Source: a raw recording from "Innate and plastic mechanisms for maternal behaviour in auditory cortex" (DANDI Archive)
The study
Isolated mouse pups emit ultrasonic distress calls, and virgin females can learn to retrieve them while co-housed with a mother and litter. The authors imaged excitatory or inhibitory neurons in female auditory cortex during tones, pup calls and tempo-morphed calls, to ask how much of the sensitivity to calls is innate and how experience and oxytocin shape it.

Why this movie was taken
It belongs to the inhibitory-neuron set from co-housed (experienced) virgins. Mouse EV44 (C57BL/6), left auditory cortex in vivo, two-photon. The single grey panel shows a calcium indicator (type not recorded); a cell brightens as calcium rises with firing. Pup calls were played; the session name lists calls j1a, j8a and j3a, and the file notes class j1a and j3a as non-prototypical. Sound times are not stored, so changes cannot be matched to calls. Excerpt: raw frames 922-1155 of 1220, about 3.9 frames per second, clock 0 to 58.62 s. A 5-frame (1.3 s) running mean blurs fast changes; light spatial smoothing; fixed contrast; no motion or bleaching correction; grain is photon noise. Scale not recorded; the picture may be rotated or mirrored.

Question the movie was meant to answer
Do inhibitory neurons in this field change brightness during a pup-call session, and if so which ones, when and how strongly?

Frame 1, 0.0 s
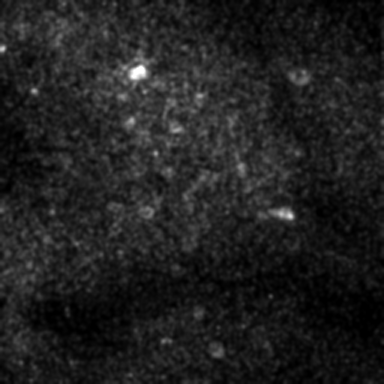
This is a layer of auditory cortex in a living, call-experienced virgin female, where a calcium indicator reports on inhibitory neurons. These GABA-releasing cells are a minority of cortical neurons. In other work they receive thalamic and local excitatory input and shape how strongly, and how selectively in time, neighbouring excitatory cells answer sound. Spikes open voltage-gated calcium channels, calcium binds the indicator, and the soma brightens for roughly a second, so the signal is a slow proxy for firing. The session asks which of these cells the pup calls recruit, including non-prototypical ones.

The labelled somata are sparse, as expected of interneurons. Several are dim rings with dark centres, which fits indicator filling the cytoplasm but kept out of the nucleus, the usual look of a healthy cell. Between them lies a faint mesh of dendrites and axons, and the darker bands are probably shadows of overlying vessels. Two structures stand out: a compact, very bright soma and a tapered one that seems to run into a process. Either could be firing, or could simply hold more indicator or be chronically calcium-loaded; one frame cannot separate these. Most other cells sit near background, consistent with low activity, though weak expression would look the same.

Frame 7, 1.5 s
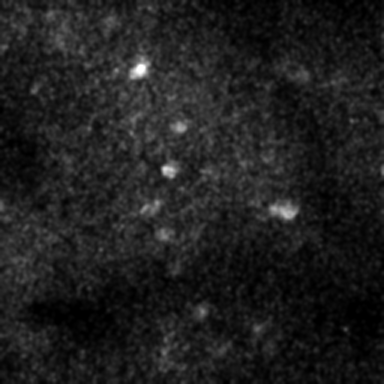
Several inhibitory neurons brighten together here, most strongly the central one, and this is probably a real calcium rise that starts just before the cortex moves. The central soma climbs from about 0.3 s, is strong by 1.0 s and peaks near 1.3 s at almost four times its starting signal. The soma nearest the brightest cell, the tapered cell and a faint soma between the ringed cell and the dark band rise over the same second. Until about 1.0 s the labelled cells keep their places and the fine processes stay sharp, so spike bursts opening calcium channels explain the early rise better than a new slice through the cells. Shared excitatory or neuromodulatory drive could recruit several at once.

Movement enters from about 1.3 s. The somata begin to slide, fine processes and puncta blur away, a ring in the lower tissue fades, and the tapered cell broadens into a rounder body, partly because the averaging mixes displaced frames. The end of the rise may therefore include some depth change, and a small depth shift before the slide cannot be excluded. The brightest soma stays bright throughout, too near the display limit to show a clear transient.

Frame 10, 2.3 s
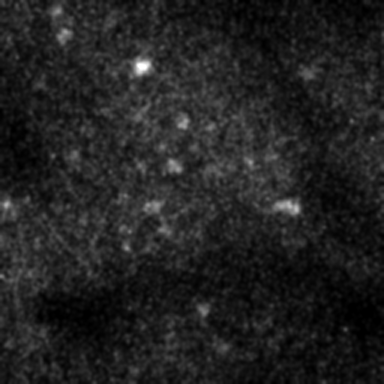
The cortex is now sliding under the focal plane, by about a third of a soma width between 1.5 and 2.3 s, and this accounts for most of what the inhibitory neurons appear to do. The brightest soma, the central cell, its neighbour above and the tapered cell all slide the same way, which separate firing events could not produce.

The central neuron dims steadily over this interval. Calcium being pumped out after its burst could give that decay, but its neighbours do not hold still: the cell also changes shape, two somata emerge in the far corner beyond the brightest cell, one sharpens at the edge, and thin neurites and puncta return while faint somata lower down fade. The fall therefore cannot be credited to clearance alone. The rise began before the slide, so it remains a reasonable candidate for firing. A posture shift by the mouse is a plausible cause of the movement, since breathing and heartbeat would largely average out. The brightest soma again shows no clear transient.

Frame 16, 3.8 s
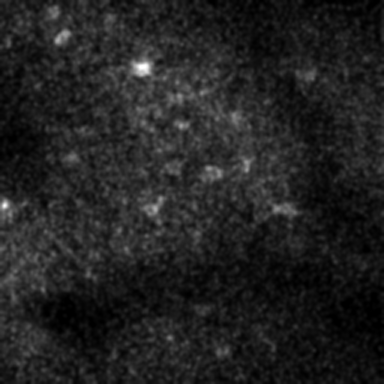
The cortex reaches its greatest displacement near 2.6 s, about half a soma width, then comes part of the way back and stays displaced, so the inhibitory neurons are being cut in a new plane. Just beside the central cell, a soma that was only a haze until 2.8 s resolves from about 3.1 s into a ring with a dark centre, then holds. The focal plane has probably moved from its edge to its middle, where the nucleus excludes indicator. Firing could have raised its cytoplasmic signal too, but would not by itself turn haze into a ring.

One of the far-corner somata beyond the brightest cell sharpens to its peak near 2.8 s and has dimmed by 3.8 s. The central neuron pales to a faint disc, the cell above it shrinks to a sliver, and a lower soma and several puncta stay lost. The tapered cell dims and thins; calcium clearance after its earlier rise and the new plane could both contribute. The brightest soma changes little, so its brightness probably reflects high indicator content or sustained calcium. No clear transient can be separated from the movement.

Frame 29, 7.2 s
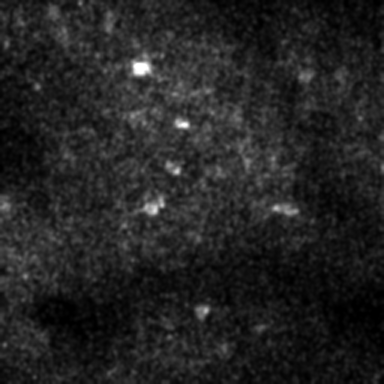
The cortex now holds a nearly steady, displaced position, and several inhibitory neurons brighten in a way that calcium entry could explain. The brightest soma rises between 4.9 and 5.6 s and stays up to 7.2 s, with part of it at the display limit. The ringed cell brightens step by step from about 5 s, first modestly and then more steeply after 6.7 s, keeping its ring. From about 6.2 s the central neuron, the cell above it and a soma beyond the dark band rise together and are clearly bright by 7.2 s. The labelled cells move little while this happens and the fine texture changes only slowly, so spiking shared by several interneurons is a better account than a sudden new slice. Common excitatory input or arousal could provide it, but the cause is not visible.

Some slow change in depth may continue. The ringed soma beside the central cell, the far-corner pair and the edge cell fade over the same seconds. Those losses could be refocusing or calcium falling in other neurons, and the movie cannot separate them.

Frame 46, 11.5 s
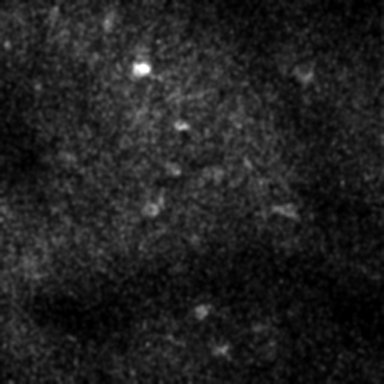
Four inhibitory neurons brighten together and then fade on different schedules, the best case so far for real calcium transients. The soma nearest the brightest cell, the ringed soma with a short stub of process, the central neuron between them and a soma beyond the dark band all rise through 7.2 s and peak between about 8 and 9 s. The ringed cell reaches roughly three times its signal of 4 s earlier, keeps its position and is largely down by 10.0 s. The central neuron fades over similar seconds, while the soma nearest the brightest cell stays bright to 10.8 s and is dim by 11.5 s. The soma beyond the dark band declines more slowly. The cortex stays nearly still, although displaced from its starting place, so spike bursts followed by calcium clearance at cell-specific rates fit best. Shared drive would explain the common onset.

The mesh of dendrites and axons is also brighter than in the calm start of the movement, peaks near 10.5 s and dims by 11.5 s, which probably reflects activity across many processes. The tapered cell brightens modestly to about 9 s. The brightest soma stays near the display limit, which would hide modest changes. Whether calls drove any rise is unknown.

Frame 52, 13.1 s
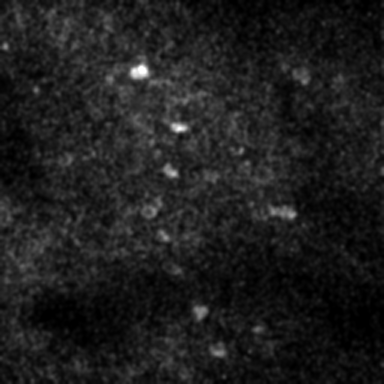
The cortex slides back toward its starting position, by roughly a fifth of a soma width between 12.0 and 13.1 s, and several inhibitory neurons brighten as it does so. The cells barely change until about 12.3 s. Then the soma nearest the brightest cell and the central neuron brighten together through 13.1 s, while the tapered cell broadens into a lumpy body. Two faint somata emerge between the ringed cell and the dark band, the lone soma across the field from the brightest cell rounds out, and neurite-like streaks fade.

Return to an earlier plane explains the restored outlines and puncta, and the averaging mixes frames from both positions. It may not explain all the brightness. The central neuron and the upper of the two faint somata also brightened around the first slide, before most of the displacement had happened. Activity tied to movement or arousal is therefore possible: in mouse visual cortex, running raises activity in several interneuron classes during visual stimulation (PMC5030095). This interval alone cannot separate the two. The stub-bearing cell stays a dim ring and shows no new transient.

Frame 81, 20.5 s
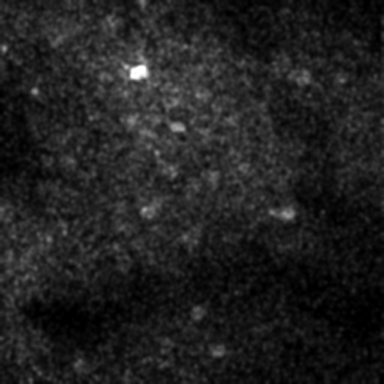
With the cortex back near its starting position and nearly still, several inhibitory neurons complete calcium rises and then decay at their own pace. The soma nearest the brightest cell keeps brightening after the slide ends, peaks near 14.8 s, stays well up to 19.2 s and is dim by 20.5 s. Several seconds up would need repeated spiking rather than one burst. The tapered cell peaks later, near 16.4 s at roughly twice its 13 s signal, and fades by 19-20 s in place. The central neuron, the two faint somata below the ringed cell and the soma beyond the dark band fade in turn between about 14 and 18 s. Somata drift by less than a tenth of their width and the fine texture stays the same, so staggered clearance of calcium explains this better than slices leaving focus. A small, slow change in depth could still add to it.

A short side process of the brightest cell shows at 16.6-16.9 s, probably a dendrite with raised calcium. From about 19.5 s the whole mesh of dendrites and axons brightens, by about a fifth at 20.5 s, while the ringed and tapered somata do not follow. Population activity in many fine processes fits this. It comes about 10 s after the previous mesh peak.

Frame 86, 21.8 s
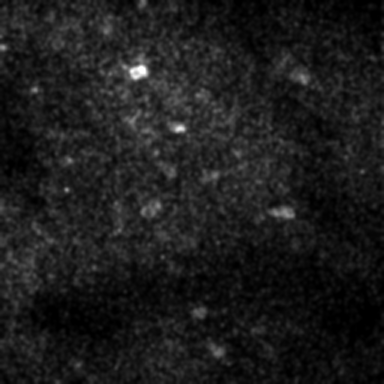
The rise in the mesh of dendrites and axons ends here, while the inhibitory somata stay in place and a few change modestly. The mesh peaks near 20.7 s and is almost back to its earlier level by 21.8 s, a time course suited to a short episode of activity followed by calcium clearance. In mouse visual cortex, this neuropil signal reflects many axons and dendrites pooled and can be more reliable than single somata (PMC5519560).

The soma nearest the brightest cell brightens again from about 21 s, at one end first. Calcium could rise unevenly within a cell, but photon noise is large enough at this size to distort the shape, so the brightening is more secure than its pattern. The soma beyond the dark band also rises a little. The brightest soma dims slightly and shows a dark centre at about 21.2 s; a modest calcium fall would bring its indicator-poor nucleus out of display saturation. The ringed and tapered cells show no change beyond noise, and nothing indicates that the cortex moved.

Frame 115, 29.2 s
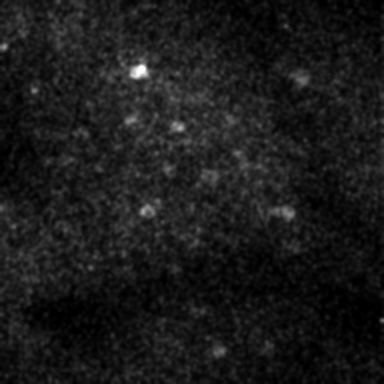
The soma nearest the brightest cell ends its bright episode here, probably by calcium clearance. It is brightest near 22.3 s, falls to about half by 24.3 s in the same place, and recovers only partly as a dimmer body by 27.9-29.2 s. Pumps and buffers could clear calcium that fast once spiking slows. One soma of the pair beyond the dark band fades from 21.8 s and is nearly lost near 25 s, while its partner persists, so the decline is not shared by all cells. The cortex is almost motionless, with the same fine texture throughout, which makes a depth change a weaker explanation for both.

A side process of the brightest cell shows at about 26.5 and 28.5 s in the same place as at 16.6 s, fading between. Brief calcium entry into one dendrite would fit, without a soma rise that the display could reveal. The mesh of processes stays at its lowest level through most of this stretch. The ringed, tapered and lone far-side somata stay visible without a clear transient; their small changes of outline are within photon noise.

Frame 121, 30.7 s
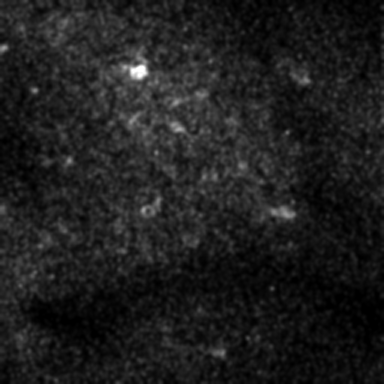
The mesh of dendrites and axons brightens again across the upper field, and the inhibitory somata do not rise with it. The rise starts after about 29.5 s and reaches a fifth or slightly less above its previous level by 30.7 s, about 10 s after the last one. Neurite-like streaks stand out between the brightest cell and the middle of the field, and the brightest soma shows short extensions, as expected if calcium enters many fine processes together. The labelled cells keep their positions and the surrounding texture is unchanged, so a slip of the cortex is not needed to explain this. The regular spacing hints at a repeated drive, perhaps the playback, but sound times are missing.

The somata are mostly quiet. The soma nearest the brightest cell dims slightly, within its usual fluctuation. The ringed cell is a thin ring with a short stalk, probably its own dendrite. The tapered cell brightens slightly near 30.2 s, at most a small calcium rise. The lone soma across the field from the brightest cell is dimmer than it was two seconds earlier.

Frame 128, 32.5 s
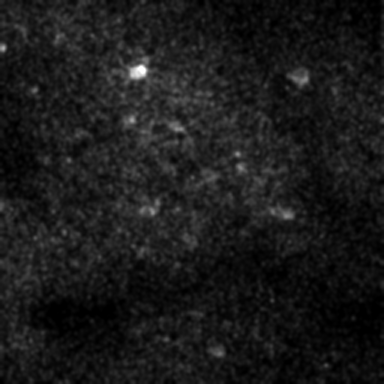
The brightening of dendrites and axons subsides, and the inhibitory somata stay in place with only modest changes. The mesh falls steadily from 30.7 s and is back to its low level by about 32 s, the brightest cell's short extensions weaken and the neurite-like streaks pale. Calcium being cleared from many processes after a short shared episode would do this, and it repeats the fall after 20.7 s.

The lone soma across the field from the brightest cell brightens again and regains a rounded outline by 31.7-32.5 s. This exceeds its usual noise, so a small calcium rise is possible, although it mainly restores its level of a few seconds earlier. The tapered cell dims gradually, which could be slow clearance. The soma nearest the brightest cell thins to a faint streak by 32.5 s, close to its resting level. The ringed cell's outline breaks up without a measurable change in signal. The field has not moved, so none of this requires a new slice, and no cell shows a strong transient.

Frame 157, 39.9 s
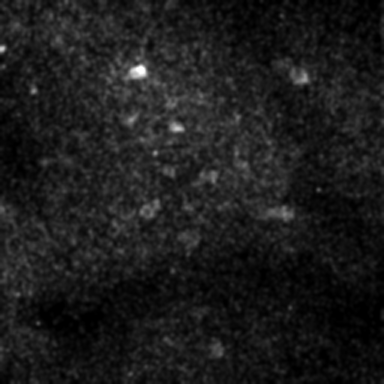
The soma nearest the brightest cell gives a clear calcium transient. Only a faint streak at 32.5 s, it becomes a compact, very bright body by 33.8 s, at nearly three times its 32.5 s signal, is dimmer at 35.1 s and nearly lost at 36.3 s, all in the same place. A burst of spikes followed by calcium clearance fits this time course, with the averaging hiding the true onset. This is the same neuron that was bright near 8 and 15 s. The ringed and tapered cells do not change beyond noise, and the field neither moves nor changes its fine texture, so a depth change is a poor explanation.

The central neuron rises weakly near 34.3 s, which may be shared input or noise. The mesh of processes also brightens briefly near 33.5 s. The bright neuron recovers partly by 39.9 s, probably a second, smaller calcium rise. The brightest soma dips slightly near 33.3 s, and its side process shows again between about 36 and 38.7 s, consistent with calcium in a dendrite. Whether a call drove the peak is unknown.

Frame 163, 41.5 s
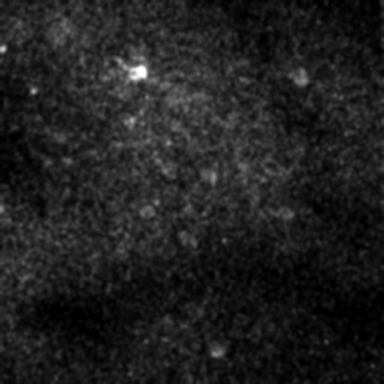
Dendrites and axons across the field brighten once more, while two inhibitory somata lose signal. The mesh rises after 40 s and stands about a fifth above its earlier level by 41.2-41.5 s, roughly 10.5 s after the previous large rise. A side process of the brightest cell becomes distinct at 41.2 s in the same place as before. With the labelled cells fixed and the texture unchanged, calcium entering dendrites explains this better than a slip in depth. The brightest soma is too near the display limit to reveal a matching rise.

The soma nearest the brightest cell fades from 39.9 s and is nearly lost by 41.5 s, and the tapered cell shrinks to a dim remnant. Both fall while the tissue around them brightens, so spiking probably stopped or slowed. Inhibition from other interneurons is one possible cause, but this is a guess, and the somata did not fall together in this way at 30.7 s. The soma beside the central cell brightens modestly near 41 s. The ringed cell and one soma beyond the dark band keep their signal within a small range.

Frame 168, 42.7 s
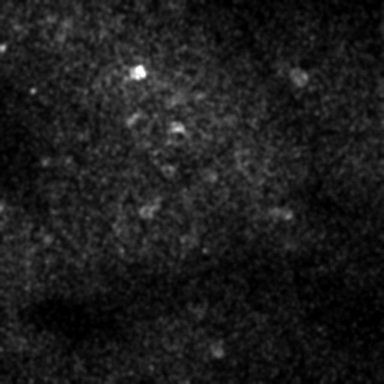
The shared brightening of dendrites and axons fades, and the soma nearest the brightest cell switches back on. The mesh falls through 42.7 s and the brightest cell's side process dims with it from 42.0 s, nearly gone by 42.5 s, while its soma stays bright. Calcium clearance from many processes would dim both together.

The soma nearest the brightest cell was nearly lost at 41.5 s. It shows as a faint curved streak at 41.7-42.0 s and a bright crescent by 42.5 s, with several times the signal of a second earlier. The rest of the field keeps its position and texture, so a spike burst is the likelier cause. Calcium should fill the cytoplasm around a dark nucleus, and with so few photons its brightness can look one-sided; a small depth shift grazing the soma is less likely but cannot be excluded. The neuron comes back on as the mesh quiets, which could be release from inhibition, though one sequence is not enough to show that. The ringed, tapered and lone far-side somata change within their noise.

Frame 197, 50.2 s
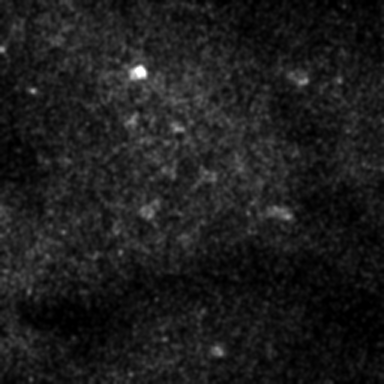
The soma nearest the brightest cell stays active for a few seconds and then quiets, most likely as calcium is cleared. After its bright crescent it dips near 44 s, brightens again as a compact body by 45.3 s, falls to less than half by 47.6 s in the same place and recovers only slightly by 50.2 s. Two rises separated by a partial fall suggest separate bouts of spiking. The cortex keeps its position and fine texture, so the changing sharpness of other cells is not good evidence for new slices.

The soma beside the central cell brightens near 45.3 s and is back down by 46.6 s, so shared input may have reached both neurons. The partner soma farther beyond the dark band dims by 47.6 s and is brighter by 50.2 s, probably a small calcium change. The tapered cell partly regains its signal by 46.6 s. The lone far-side soma looks like a disc, ring or cup at different moments, but its total signal changes little, so photon noise may cause much of this. The brightest soma shows no clear transient.

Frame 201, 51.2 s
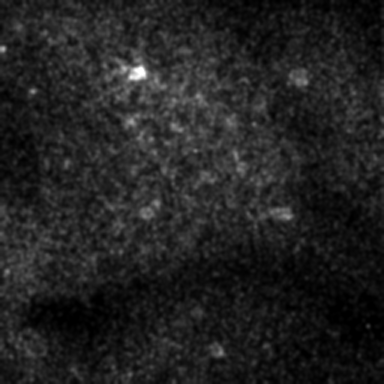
The fine mesh of dendrites and axons brightens across the upper field for the fourth time since 20 s, and this is the main event here. From 50.2 s it rises to about a quarter above its earlier level by 51.2 s, close to 10 s after the previous large rise. The brightest cell's side process appears with it, distinct by 51.2 s, and a thin process sharpens past the middle of the field. The somata stay in place and the texture is that of the previous seconds, so calcium entering many processes is the better explanation, and no slip in depth is needed. The regular spacing suggests a repeated drive. Playback of calls is the obvious candidate, but the sound times are missing.

No inhibitory soma brightens with the mesh. The soma nearest the brightest cell fades slightly, as it did more strongly near 41 s. The soma beyond the dark band dims a little. The ringed, tapered and lone far-side cells hold within their noise. The mesh may therefore report inputs or dendrites of cells outside this plane as much as the cells in view.

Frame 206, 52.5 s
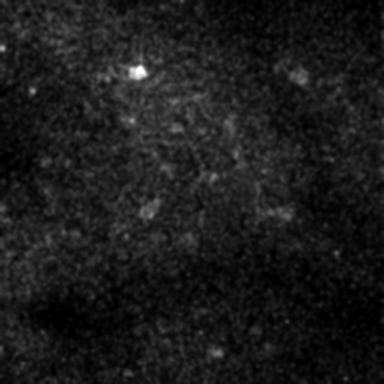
Calcium in the dendrites and axons of the field falls back after its shared rise, and no inhibitory neuron shows a clear somatic transient. The mesh pales from about 51.5 s and is near its resting level shortly after 52.5 s, and the brightest cell's side process weakens from 51.7 s and is nearly gone by 52.5 s, while its soma stays bright. A single process and the wider mesh dimming over the same second fits clearance after a short episode of activity. The same order was seen around 41-42.5 s.

The soma nearest the brightest cell is at its faintest here. Unlike at 42.5 s, it does not rebound as the mesh dims, so rebound firing is not a fixed part of the sequence. The tapered cell loses signal and its even outline, more than noise alone would give, which may be a drop in its activity. The ringed cell appears joined to its spot as one elongated body, without a measurable change in brightness. The cells keep their positions and the texture is unchanged, so a depth slip is not supported.

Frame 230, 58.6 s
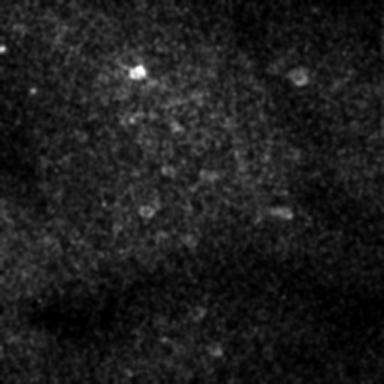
The soma nearest the brightest cell gives a modest calcium rise while the cortex stays still. It brightens by 53.5 s, peaks as a compact crescent at 56.6 s, at more than twice its level of 52.5 s, and fades by 58.6 s in place. Spiking over a few seconds followed by clearance would fit, and the ringed cell stays within its noise throughout. The soma beside the central cell is brighter between about 53.5 and 55.5 s, and a thin neurite past the middle of the field shows only at 53.5-54.5 s. Both may be brief calcium signals, though they are weak. One faint soma between the ringed cell and the dark band begins to brighten in the last second. The brightest soma stays steady.

Overall, the strongest candidates for firing are this same neuron near 8-9, 14-19 and 34 s, the ringed cell near 8-9 s and the tapered cell near 16 s. Large movement is confined to the first 13 s. After that, rises and falls of single cells on a still field are best read as calcium, although none can be assigned to a call.

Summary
Inhibitory neurons shape how excitatory neighbours in auditory cortex answer sound. Here their somata brighten when spiking lets calcium in, but they can also brighten or fade when the cortex moves. Movement matters early: the tissue slides by up to half a soma width at 1.3-2.6 s, stays displaced, and returns by 13.3 s. After that, somata drift by about a tenth of their width and the fine texture stays the same, so later changes are mostly calcium. Shifts too small to alter the texture cannot be excluded.

Several neurons brighten together around both slides and near 8-9 s. Afterwards they decay at different rates, and one neuron, nearest the brightest cell, keeps switching on and off. Separately, the mesh of dendrites and axons brightens by 15-25% near 20.7, 30.7, 41.5 and 51.2 s. The brightest soma stays bright throughout, too near the display limit to reveal changes.

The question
Yes, several do, although calls cannot be shown to be the cause. The neuron nearest the brightest cell is bright at 7-11, 13-19 and 33-35 s, with smaller rises at 42.5-46 and 56.6 s; its largest peaks are three to four times its resting signal. The ringed cell rises about threefold at 8-9 s. The central neuron peaks at 1.3 and 8.2 s, and a soma beyond the dark band at 8-9 s. The tapered cell roughly doubles by 16.4 s. Peaks before 13 s may include some movement; the later ones are cleaner. The recurring mesh signal is the response most likely to follow the playback, but no soma in view brightens reliably with it. No change can be assigned to a call type, and steady cells cannot be called unresponsive.

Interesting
1. The mesh rises recur about every 10.2 s (40 raw frames). Rises at the same step of a 40-frame cycle appear in two other pup-call recordings from co-housed virgins, one from this mouse, and only weakly in a third. A repeated stimulus is the likely cause, which is an inference. In visual cortex, neuropil pools many axons and dendrites and responds more reliably than nearby somata (PMC5519560). Confidence is high for the rhythm, moderate for the cause. Sound times and silent trials would test it.

2. The central neuron begins to brighten before the first slide, and several cells are active again around the return. Arousal or movement could drive both; in visual cortex, running raises activity in several interneuron classes (PMC5030095), and in auditory cortex, movement is reported to activate VIP interneurons (PMC6751373). Confidence is low to moderate, since depth can also shift by several microns in moving mice (PMC7318612). Body video, pupil tracking and a calcium-independent second marker would test it.

3. A dendrite of the brightest cell brightens in the same place at 16.6, 41.5 and 51.2 s, the last two with the mesh. Local dendritic calcium is plausible, but the soma is too close to the display limit to show whether it fires too. Lower gain and faster imaging of soma and dendrite together would separate these.

